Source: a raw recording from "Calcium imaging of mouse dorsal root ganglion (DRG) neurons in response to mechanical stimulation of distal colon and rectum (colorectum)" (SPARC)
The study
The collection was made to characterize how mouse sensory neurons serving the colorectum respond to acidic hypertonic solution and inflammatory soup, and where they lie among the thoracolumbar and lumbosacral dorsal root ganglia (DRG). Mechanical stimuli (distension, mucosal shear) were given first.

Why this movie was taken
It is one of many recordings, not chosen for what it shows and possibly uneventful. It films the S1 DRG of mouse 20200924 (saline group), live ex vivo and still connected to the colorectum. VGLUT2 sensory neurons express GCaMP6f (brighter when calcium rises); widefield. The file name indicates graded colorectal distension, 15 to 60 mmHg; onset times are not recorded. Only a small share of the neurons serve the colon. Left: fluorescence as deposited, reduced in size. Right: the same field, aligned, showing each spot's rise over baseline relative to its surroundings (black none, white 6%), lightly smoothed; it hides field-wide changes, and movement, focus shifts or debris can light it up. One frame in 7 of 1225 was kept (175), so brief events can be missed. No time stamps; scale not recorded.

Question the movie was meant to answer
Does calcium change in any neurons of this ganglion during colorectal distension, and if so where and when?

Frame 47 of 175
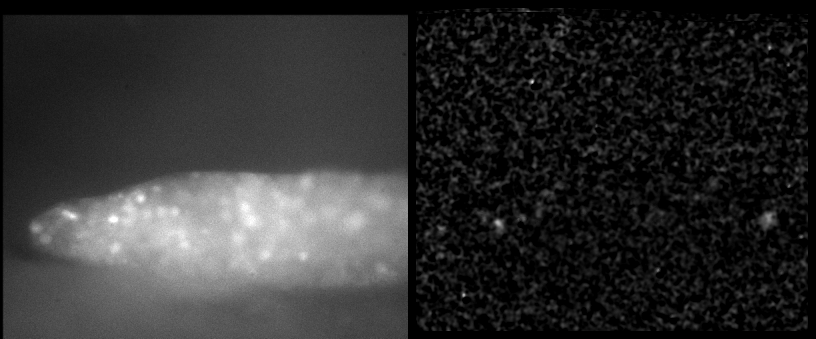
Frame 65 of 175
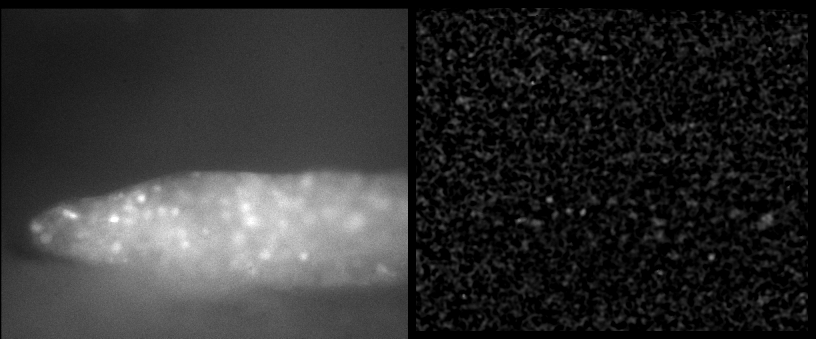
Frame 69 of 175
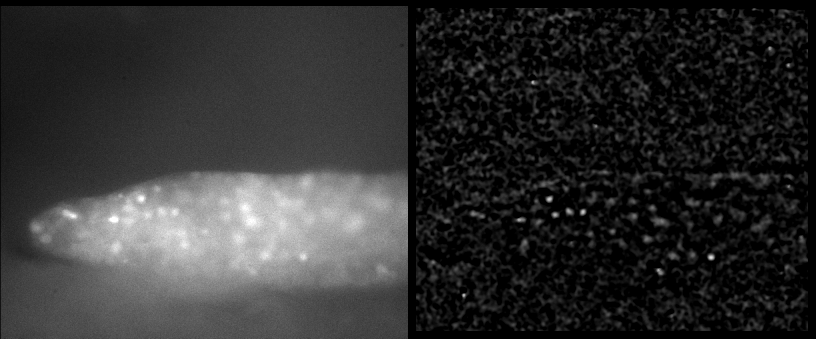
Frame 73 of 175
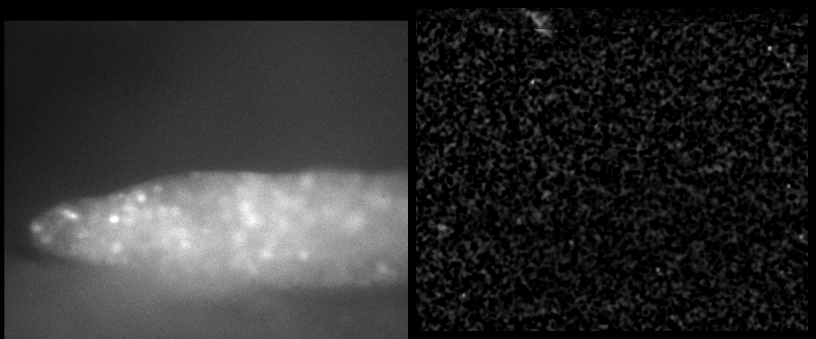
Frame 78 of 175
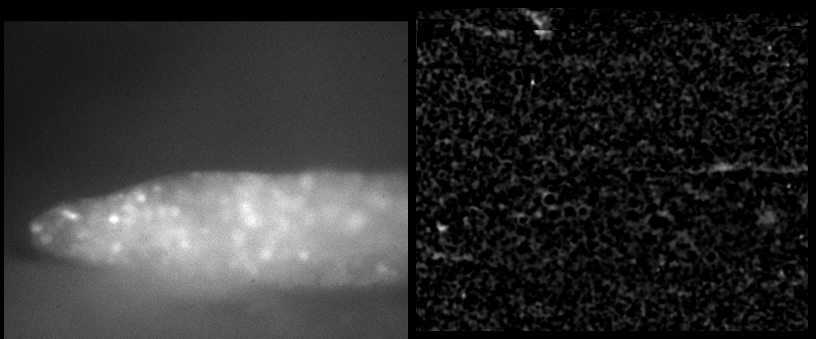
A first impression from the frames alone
A second neuron fires in separate bursts during held stretch, most strongly at the start of the largest step. Seen: a cell-sized filled spot is faint at step 2, appears repeatedly in step 3 (including a rise near frame 88), is strong just after step 4 begins, rises again near frame 116 and fades by about 123. Rings and margin hold steady meanwhile, so shared movement does not produce the bursts. Inference: an afferent that partly adapts and then fires again, perhaps driven by local contractions of the gut wall around the distending fluid rather than by the imposed pressure alone. Its growth from step to step suggests grading, but the notes say it was active in all four steps in a second recording, so a high threshold is not established.

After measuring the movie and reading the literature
A stretch-sensing neuron sometimes stutters during steady pressure
One nerve cell in one mouse's sacral ganglion brightened during three of four gut-pressure steps and clearly stopped and restarted within one of them, and probably a second; a second recording shows a similar cell at the same place, but why it restarts was not tested.

What cannot be said comes first. No test of cause was possible: there is no pressure trace, gut video or drug, and one frame in seven was kept. What is seen is one spot in one mouse.

In the deposited fluorescence a compact spot near the ganglion's lower edge brightens in three of four pressure steps (the steps are inferred from four plateaus of tissue shift). Peaks in steps 2 to 4 exceed all 33 control sites; step 1 does not. Its position is fixed within about 2 px, and residual movement is below a tenth of a pixel and uncorrelated.

The stuttering is narrower than the first reader implied. By a fixed rule, separate bursts occur in one of four steps (step 3, onsets 76, 81 and 85). The step-4 restart at 116-121 after dim frames 113-115 is clear in raw difference images, but the segments were picked by eye. Against the claim, 9 of 84 control sites also give two or more bursts in some step, so in this movie amplitude and position, not burst number, distinguish the spot.

At the registered tissue position, Lyr2 shows a compact spot with two bursts in two of four steps, one pair reaching the step's end; none of 114 controls does this in two steps. Yet only two of its four step responses exceed every control. Lyr3 is equivocal: two of four steps by rule, but diffuse, at a bright margin, with one step response above every control. No rest events above threshold appear at the site in the three movies. Movies from other mice do not test it or are negative.

The likeliest reading, about 70%, is one distension-sensitive afferent firing near step onset and then irregularly. Growth with pressure holds in one of three recordings, so neither grading nor a high threshold is established; a low threshold is only suggested. Contraction-driven firing is untested. The 2021 recipes list no nifedipine, but spaced transients occur in rectal afferent endings under maintained stretch with contraction blocked, so contractions are unnecessary. Two cells blurred together remain possible.

Subsampling cannot create a fixed spot but can distort the number and spacing of bursts. The near-blank frame 110 between bright frames is faster than the reported 1.31 s mean transient, and needs the full-rate file.

The text read in PMC7991386 does not describe this; its Figure 6 was not viewable. The nearest result opened is PMC3791392; what remains new is a single S1 soma with a similar pattern during a distension step. Interest is low.

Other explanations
(a) Re-firing driven by local gut contractions: about 15%, untested. For: the 2021 Krebs recipes list no nifedipine, the 2019 one does; muscular afferents respond to contraction. Against, weakly: no sub-step ganglion motion; late bursts differ between recordings; within-step correlation with other active sites -0.60 to +0.41, though different receptive fields need not agree.
(b) Irregular firing without contraction: part of the best explanation. Spaced transients under maintained stretch occur with contraction blocked.
(c) Motion, focus or margin artefact: below 5% for main steps 3-4; perhaps 10-15% contribution in Lyr2; about 40% in Lyr3.
(d) Drifting particle: below 3%; position fixed within about 2 px in main, and the site moves with the tissue between movies.
(e) Chance activity of a cell not serving the colon: about 5%.
(f) Two neighbouring or overlying cells alternating at one blurred widefield spot: about 10%; centroids agree within about 2 px but this cannot exclude it.

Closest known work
Nearest for the phenomenon: PMC3791392 (opened, passages). Same: maintained stretch of mouse colon evokes repeated, spaced calcium transients in single rectal afferents (mean interval 2.8 s, shortest 1.4 s). Differs: nerve endings, no pressure steps, nifedipine and hexamethonium present. Left as new: only that one S1 soma does something similar within a distension step.
Nearest for the preparation: PMC6513768 (opened, passages). Same: GCaMP6f responses of 791 afferents to 5-s steps, 8.3% in S1. Differs: passages read classify by which steps respond, not burst structure; nifedipine present.
PMC7991386 (opened, passages): likely parent method paper, as above.
PMC6288476 (opened, passages): review; muscular afferents respond to stretch and contraction. Differs: not a test in this setting.

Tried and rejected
1. Motion: residuals 0.02-0.04 px, uncorrelated.
2. Right-panel processing: bursts are in the left panel alone. Could excerpting make it? Keeping 1 frame in 7 cannot create light at a fixed spot, but it can miss or alias brief transients, so burst number and the apparent silences are uncertain at full rate. Averaging in my segments was chosen after viewing; the fixed rule gives fewer multi-burst steps (1 of 4). Widefield blur could merge two cells. Reduction and compression of the movie were not tested separately.
3. Burst count as distinctive: rejected for the main movie (9 of 84 controls).
4. Grading with pressure: holds in 1 of 3 recordings.
5. Firm response in all four Lyr2 steps: weakened, 2 of 4 exceed every control.
6. Common clock: no consistent synchrony, weak test. A probable second cell (Lyr2 x 355, y 218; Lyr3 x 267, y 206) shows two bursts in step 1 in Lyr3 only by the rule.
7. Fixed late-burst timing: within-step correlations between recordings -0.04 to 0.56.
8. Frame 110 dip as noise: 2.0% between 5.7 and 5.8% with 0.45% noise, chosen by eye.
9. First pass over two S1 movies used the wrong layout; redone, no test of the claim.

